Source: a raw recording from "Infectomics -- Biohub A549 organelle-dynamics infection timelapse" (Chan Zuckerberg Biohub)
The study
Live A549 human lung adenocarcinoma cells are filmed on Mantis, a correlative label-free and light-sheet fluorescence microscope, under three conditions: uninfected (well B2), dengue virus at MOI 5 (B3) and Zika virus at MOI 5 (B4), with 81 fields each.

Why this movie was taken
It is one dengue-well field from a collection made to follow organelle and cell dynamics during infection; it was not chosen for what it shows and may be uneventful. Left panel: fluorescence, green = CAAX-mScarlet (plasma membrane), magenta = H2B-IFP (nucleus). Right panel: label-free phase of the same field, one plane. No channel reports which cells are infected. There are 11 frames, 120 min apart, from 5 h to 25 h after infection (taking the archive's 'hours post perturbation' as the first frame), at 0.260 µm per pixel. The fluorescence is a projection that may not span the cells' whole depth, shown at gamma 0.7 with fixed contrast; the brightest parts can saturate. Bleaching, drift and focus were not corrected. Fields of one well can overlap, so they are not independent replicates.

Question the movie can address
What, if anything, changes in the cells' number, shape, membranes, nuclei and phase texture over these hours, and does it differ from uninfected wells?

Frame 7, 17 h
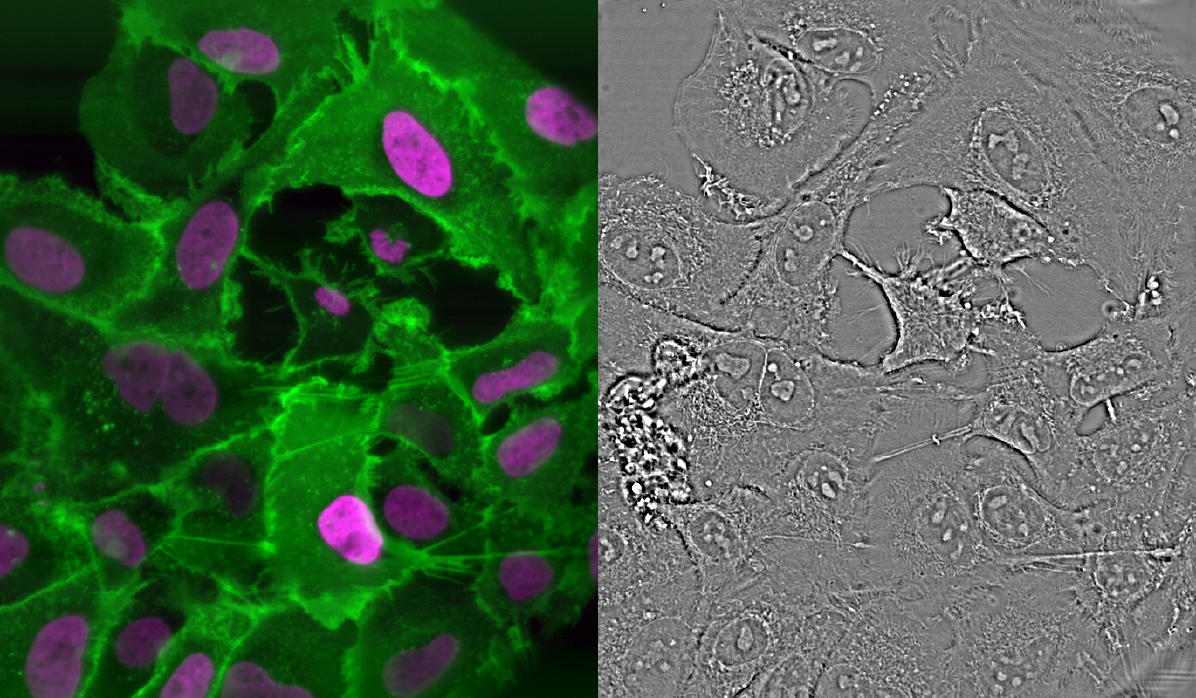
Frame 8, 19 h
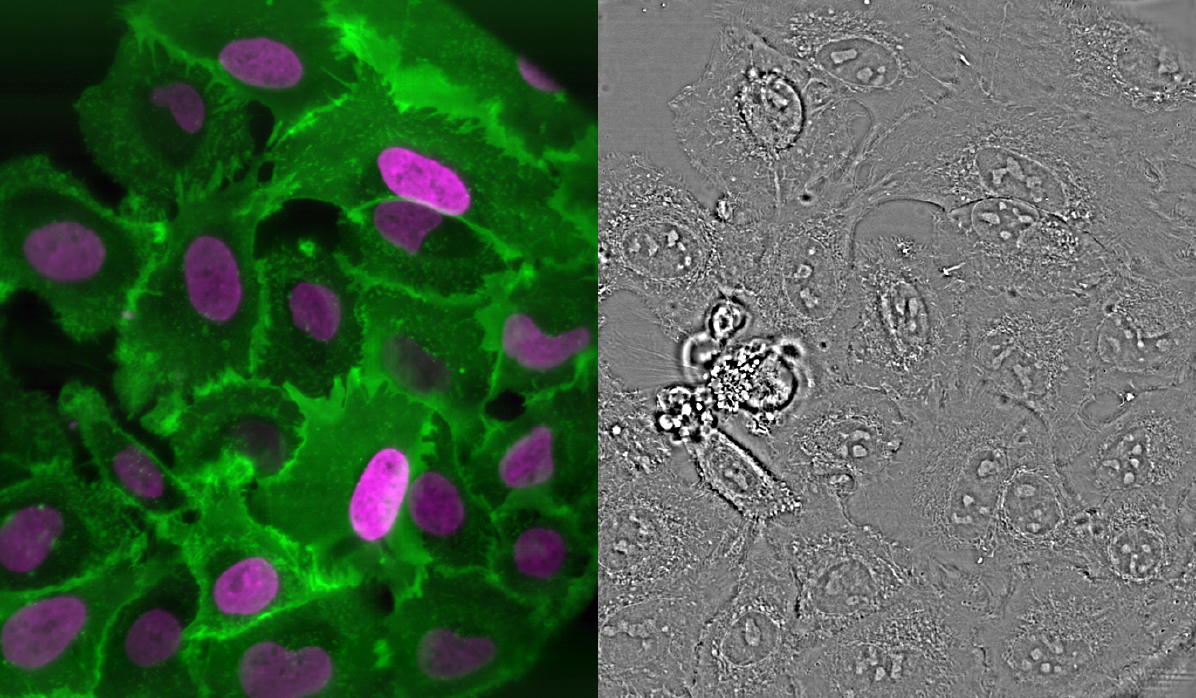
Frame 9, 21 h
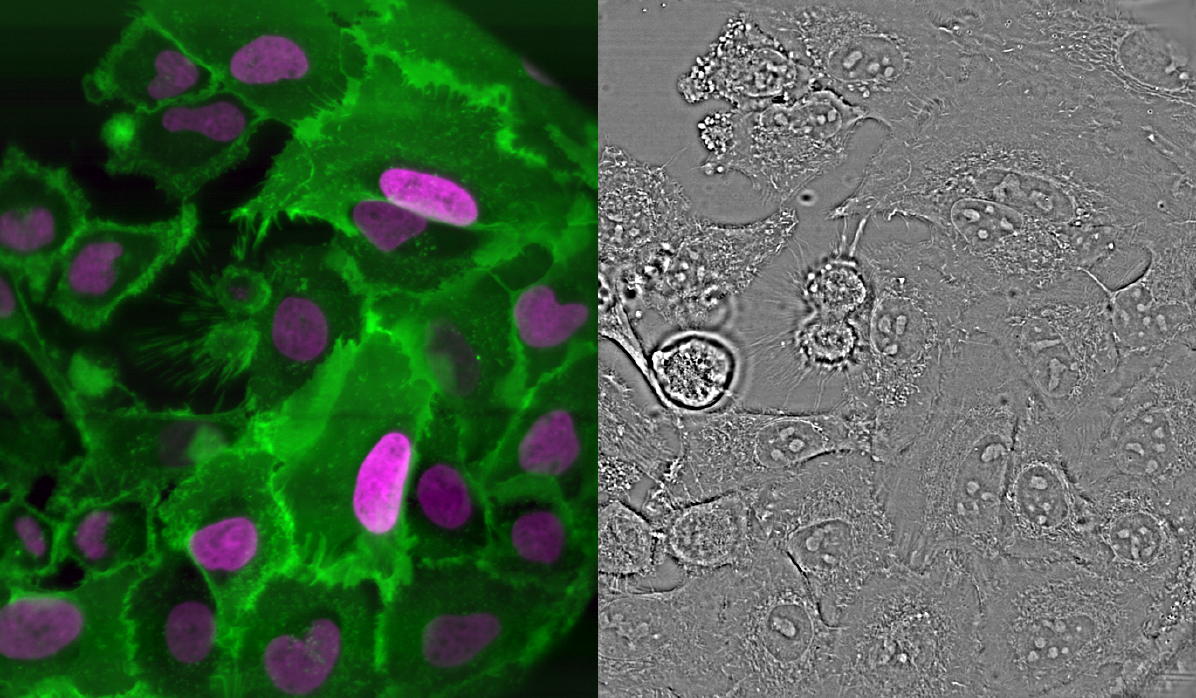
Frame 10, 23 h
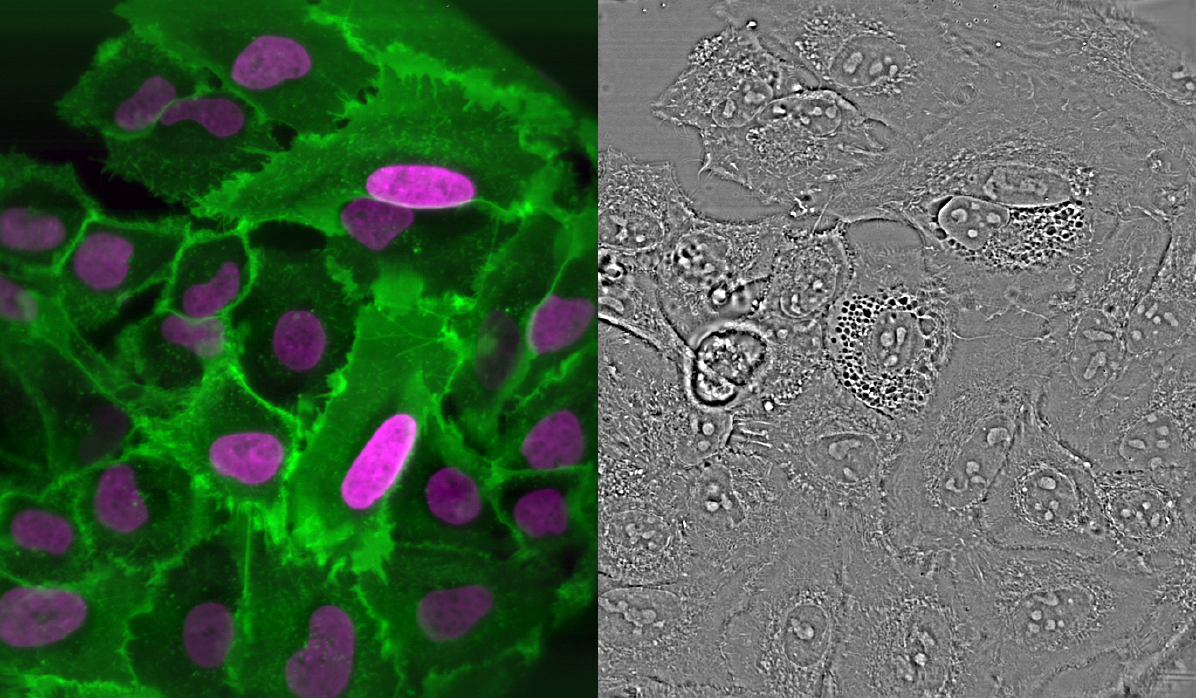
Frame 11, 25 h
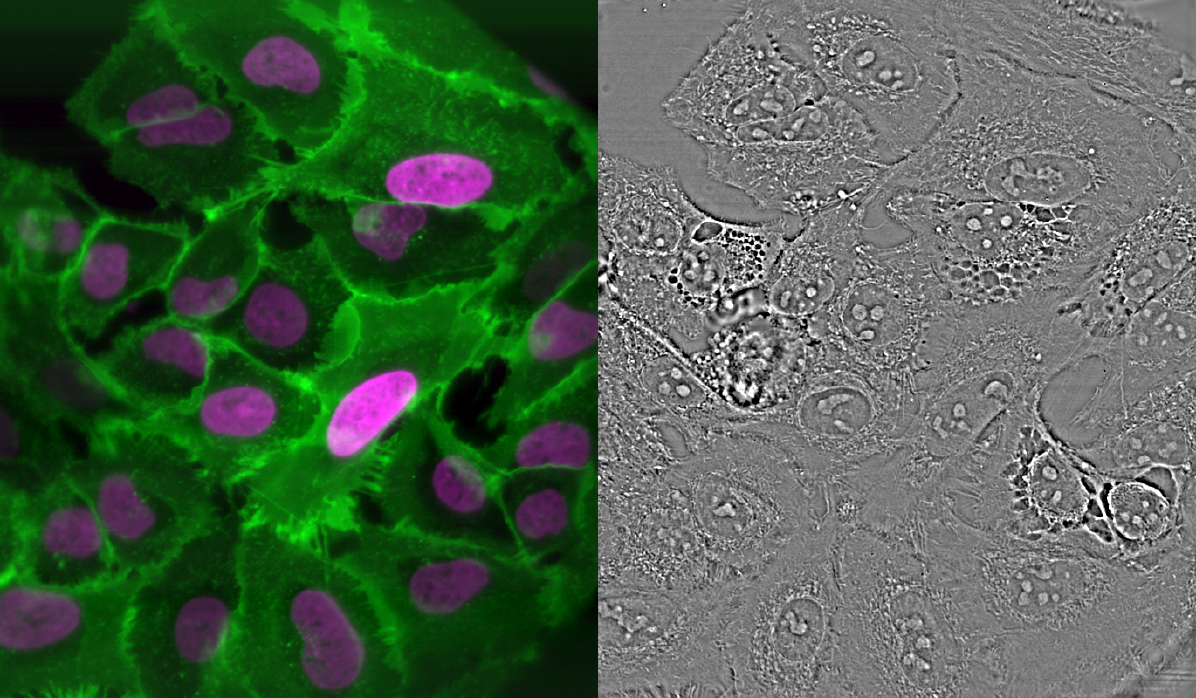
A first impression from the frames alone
Dense perinuclear vacuoles arise within about two hours and largely clear from one sister while her sister keeps them. Seen: neither sister is vacuolated in phase at 21 h and both are at 23 h. At 25 h one has finely granular cytoplasm again, while the other holds a paler, foam-like lattice. Both keep smooth nuclei. Known: flavivirus-linked vacuolation from ER is usually described as lasting or progressing to death. Inference: fast clearance fits a reversible osmotic or endolysosomal swelling, or macropinosomes, better than terminal paraptosis-like ER collapse. Sisters that start together but end differently would make a natural paired comparison. The single phase plane leaves a focus contribution possible.

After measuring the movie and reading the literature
Bubbles fill sister cells; one cell clears them
In one field of a dengue-exposed dish, two sister cells filled with tiny dark bubbles within the same two hours, and in the next picture one of them looked normal again while the other still held its bubbles.

The claim rests on one cell. Of two sister cells that filled with small vacuoles between 21 and 23 h, one (A) looked normal again at 25 h and one (B) did not. Neither another focal plane nor an infection or organelle marker was available, so complete clearing, cause and mechanism remain untested.

The description holds up. The mother has one nucleus at 15 h, two chromatin masses at 17 h and two spread daughters at 19 h. Both have ordinary granular cytoplasm at 21 h. Compact dark spots near A's nucleus number 1, 7, 66 and 3 from 19 to 25 h; the dark fraction falls from 0.193 to 0.056, close to its earlier level, though still in the upper part of the uninfected range. B's dark fraction rises from 0.087 to 0.131. B's vacuoles look larger and paler, but size measurements support this weakly.

The single plane could have produced the loss if the vacuoles moved out of focus. Blurring should leave coarse texture behind; A at 25 h has none above its 19 h level. Its nucleoli are sharp, and other cells' vacuoles are clear in that plane. I had no known defocused vacuole to validate this test, so about 20% remains for focus. The fluorescence projection does not affect the phase finding, but it could hide membrane rims: none were seen, which argues weakly against macropinosomes.

The link with dengue is only suggestive. Six cells here and one in the other dengue field opened vacuolate by 25 h. Against it, one of three uninfected fields has a cell with a smaller cluster, and the one Zika field shows none apart from a dying cell. There is one well per condition.

Common onset in sisters is not a rule. A and B start together; so does the lower-right pair, whose birth at 11-13 h is inferred. A third pair, recognised by dim nuclei, is split: one vacuolated, one not, at 25 h.

The record has no paper. The nearest work I opened is on BK polyomavirus, where endolysosomal vacuoles come and go over a day or more. Zika vacuolation with paraptosis-like death is also known; the key Zika paper could not be opened. What is left as new is one dengue-exposed cell clearing within two hours while its sister does not. The archive's 3D phase volume and remaining fields are the next check.

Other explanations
(a) Focus or a vertical move of the vacuoles hides them at 25 h: about 20%. For: one plane, the cell moves about 10 µm and changes shape. Against: no coarse blurred texture, sharp nucleoli, B and others vacuolated in that plane. Only the 3D volume excludes it. (b) Macropinosomes or methuosis-like: about 10%. For: drug-treated A549 cells do this (PMC9267113, abstract only). Against: no CAAX rims, weak correlation 0.07-0.13; the projection may miss rims and CAAX may leave vesicles fast. (c) Non-viral stress (light, culture) as the cause of a real swelling: about 40%, overlapping with the main reading. For: the uninfected cell, the absence in Zika. Against: 7 cells in 2 dengue fields versus 1 in 3 uninfected. (d) A between two waves on the way to paraptosis: cannot be excluded; the movie ends at 25 h. (e) Wrong cell tracked: below 5%; nucleus, nucleoli and neighbours match. (f) Lipid droplets: unlikely, as dense droplets should be bright here like nucleoli (inference).

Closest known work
Nearest opened: PMC11581322: BK polyomavirus causes transient vacuolation in a fraction of renal cells from about 3 h, gone by 36-48 h, apparently without harm; vacuoles are endolysosomal. Same: virus-exposed, reversible, subset. Differs: other virus, very high MOI, about a day, no sister comparison in passages read. What is left as new: clearing within one 2 h step in one of two dengue-exposed sisters. PMC9555206 (opened) and PMC7508361 (opened): Zika vacuoles and paraptosis in neural progenitors and myoblasts; no single-cell reversal in passages read. PMC8121593 (opened): dengue vacuolates blood monocytes at 24 h (82.5% against 24.1% in mock), stained preparations, no time course per cell. PMC5470047 (Monel 2017, Zika vacuolation and paraptosis-like death; could not be opened): reversal unchecked. PMC9267113 (abstract only): macropinosome-derived vacuoles in A549. PMC6039982, PMC6299096 (abstracts only): sister or pedigree correlation in toxin or drug response, not viral vacuoles.

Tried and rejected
A general dark-blob count did not isolate vacuoles: it rose in all movies, uninfected included. A stricter round-spot detector found A at 23 h (cluster 19) and the uninfected cell (12) but missed lattice-type vacuoles such as the other dengue cell (4), so its low counts are not proof of absence; fields were also inspected by eye. CAAX rims looked for, not found. Blurred remnants of A's vacuoles looked for at coarser scales, not found; I had no known out-of-focus vacuole as a positive control for that test. Watershed compartment size barely separates 23 from 25 h in B and does not separate vacuolated from ordinary cytoplasm. 'Sisters always start together' rejected: the dim pair is split. Synchrony was not tested statistically, as pedigrees are incomplete.

